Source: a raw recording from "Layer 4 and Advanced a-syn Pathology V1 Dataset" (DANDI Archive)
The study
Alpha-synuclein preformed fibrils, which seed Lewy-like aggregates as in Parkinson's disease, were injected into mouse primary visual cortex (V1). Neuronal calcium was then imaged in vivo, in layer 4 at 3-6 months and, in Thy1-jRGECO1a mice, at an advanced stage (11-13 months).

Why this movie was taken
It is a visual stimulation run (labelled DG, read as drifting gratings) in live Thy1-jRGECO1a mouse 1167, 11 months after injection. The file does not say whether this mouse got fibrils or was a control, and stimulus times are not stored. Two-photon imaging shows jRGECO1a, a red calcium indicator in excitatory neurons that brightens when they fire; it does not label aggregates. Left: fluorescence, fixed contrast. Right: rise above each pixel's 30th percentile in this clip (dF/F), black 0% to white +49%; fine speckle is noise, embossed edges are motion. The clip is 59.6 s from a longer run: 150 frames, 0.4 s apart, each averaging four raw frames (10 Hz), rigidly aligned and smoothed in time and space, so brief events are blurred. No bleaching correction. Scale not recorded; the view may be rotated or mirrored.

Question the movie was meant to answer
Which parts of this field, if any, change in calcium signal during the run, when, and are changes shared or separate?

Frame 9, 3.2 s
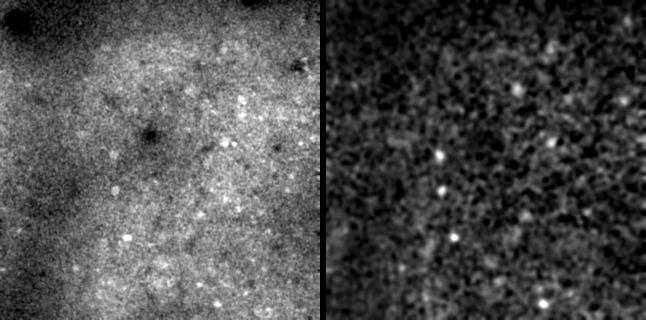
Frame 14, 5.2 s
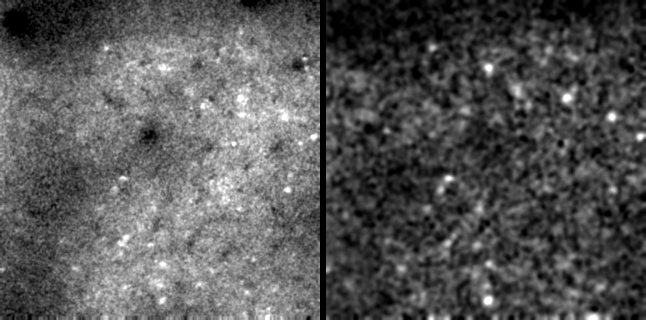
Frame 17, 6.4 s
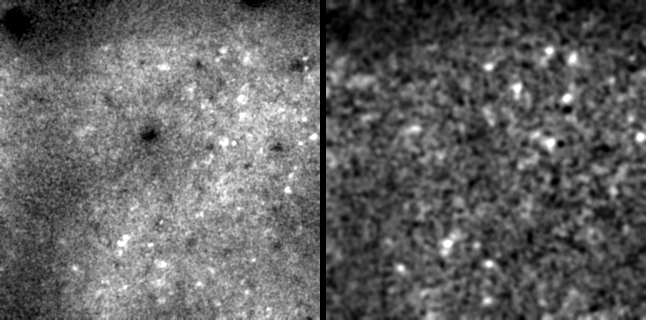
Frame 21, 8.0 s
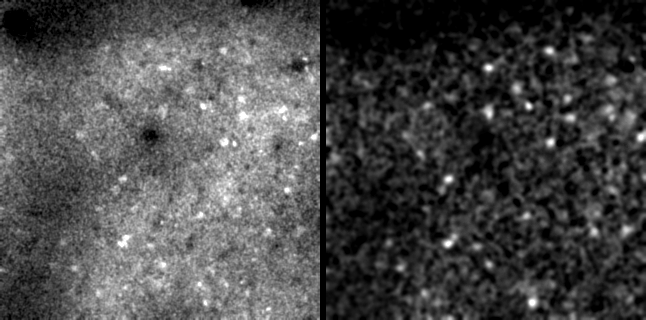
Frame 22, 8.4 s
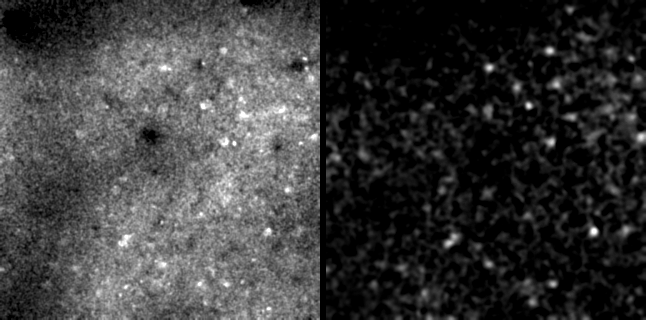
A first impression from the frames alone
One soma keeps its place in a 4 s clock for the whole clip, with timing errors that do not add up. Seen: its events near 2.8, 6.8, 14.8, 19.2, 22.8, 31.2, 34.8, 43.0, 46.8 and 54.8 s all fall within about 0.4 s of one phase of a 4 s cycle, and it resumes on time after weak or missing turns. Inference: a free-running cellular or network oscillator would accumulate jitter and would probably reset after a miss, so an external clock, probably the stimulus, is favoured. The cell answers strongly in about ten of fifteen turns, which would be broad for a sharply direction-tuned neuron. A response to stimulus onset, or broad tuning, would fit.

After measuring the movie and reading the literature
Visual cortex cell follows a four-second outside beat
One brain cell in the mouse visual cortex brightens near the same point of a 4-second cycle on most turns for a minute, and other sites in its field and in a second mouse share that cycle, so it is most likely following the visual stimulus rather than an inner rhythm.

The stimulus log, the full 10 Hz run and a spontaneous recording of this soma are all unavailable. What drives the cell is therefore inferred, not tested.

The cell is real. It is a ring-shaped soma beside a steady bright point, and it brightens by roughly 17 to 37% repeatedly. Its signal peaks at one cycle in 4.0 s, about 24 times nearby frequencies, with or without background subtraction. Motion and the bright point carry no such rhythm. Smoothing and averaging blur peak times, and ten averaged frames make exactly 4 s, but fine-grain noise shows no ten-frame cycle here.

The first reader's list mostly holds. Ten of ten events are present, eight within 0.4 s of one phase; those near 19 and 31 s are 0.44 and 0.69 s late. Off-beat signal at 0, 8.4, 12 and 40.5 s was left out. On-beat signal exceeds off-beat in 12 of 14 turns.

Do the errors fail to add up? Shuffling the intervals breaks the timing (p 0.001 to 0.012), yet a simulated free-running oscillator of matched jitter looks this regular 8 to 16% of the time. One cell in one minute cannot decide it.

Other sites decide more. Thirteen of 52 distinct active sites here share the 4 s period, against at most three at other frequencies; in another mouse, 1160, 19 of 48 do, against at most four. These are bright-variance sites, not verified cells. In both movies they form two groups about 2 s apart; this soma is in the earlier one. The second run of this mouse shows the rhythm strongly across the field, but in only 7 of 46 sites and without two groups.

Several results go against a simple story. Mice 1214 and 1215 show no site-level rhythm (3 of 50 and 1 of 44). The spontaneous run lacks it, but is nearly silent. A 32 s repeat, expected from eight 4 s trials, is clear only in this movie; an earlier test that favoured it in three movies also fired falsely in the spontaneous one. I put eight trials at about 55%.

The best reading is ordinary visual drive: a V1 neuron answering most trials of a 4 s stimulus cycle, about 92% likely. Grating-locked responses in this mouse line are published. No source paper was found. What is left is an estimate of the missing trial timing, which is protocol rather than biology. Nothing here bears on synuclein, since treatment is unknown.

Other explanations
1. Intrinsic cellular or local-network oscillator at 4 s: about 3%. For: one cell's timing does not reject it (p 0.08-0.16); two stimulation movies lack the rhythm. Against: same period in a second mouse (19 of 48 sites).
2. Brain-wide or bodily rhythm (arousal, vasomotion): about 3%. For: shared field signal. Against: 4.00 s in two mice and two phase groups about 2 s apart in 2 of 3 movies tested. Brain state not recorded.
3. Motion, bright-point bleed-through, monitor light or processing: about 1% for the soma. The averaging gives exactly 10 frames per 4 s, so a ten-frame codec or processing cycle was tested: fine-grain noise ratio is 0.91 here and 0.74 in mouse 1160, but 7.9 in the second 1167 run, where it may just follow the brighter field. Monitor light could add to that whole-field signal; it cannot explain a ring-shaped soma with skipped turns and opposite-phase sites.
4. Chance choice of a regular cell: about 1%. For: it ranks first among sites by variance and was hand-picked. Against: 0 of 500 random event trains matched it over all periods; 13 of 52 sites share the period.
Within the stimulus account, onset response, broad tuning and state gating remain open.

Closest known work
Nearest: PMC6181368 (opened): Thy1-jRGECO1a mice, V1 layer 2/3, drifting gratings in eight directions, subsets of cells with tuned, stimulus-locked responses. Same: indicator line, area, probably the stimulus class. Differs: anaesthetised, no fibrils, known stimulus times, 29 Hz; the passages read do not state a 4 s trial. What is left as new: only the inferred 4.0 s trial period of this deposit, which is protocol, not biology.
PMC4177405 (opened): Thy1-GCaMP6 V1, eight directions, 4 s blank plus 4 s grating. Differs: 8 s trial, green indicator, no pathology.
PMC8643497 (opened): fibril-seeded mice, two-photon calcium imaging, raised spontaneous activity and whisking response. Differs: somatosensory cortex, striatal injection, no gratings found in the passages read.
PMC7092962 (abstract only): share of mouse V1 neurons responding to gratings rises with depth.

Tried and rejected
Rejected as causes of the soma's rhythm: image motion, bright-point bleed-through, surround subtraction, duplicate frames, a ten-frame processing cycle. Weakened on recheck: the eight-turn sequence, because the first permutation test also fired in the spontaneous movie (p = 0.005 at nine turns) and the stricter test is clear only in this movie. First site counts (13, 9 and 22 of 60) included sites that could be the same cell; replaced by distinct-site counts. Not testable: the soma in the other 1167 runs (best image match 0.07-0.08); its tuning (seven pairs). Detection control: a 4 s signal added to 20 spontaneous-run traces raised the count from 1 to 6, 15 and 21 at 0.25, 0.5 and 1 SD, but that run has 0 sites with clear transients against 25 here. The first motion script failed on a library option and was rerun.

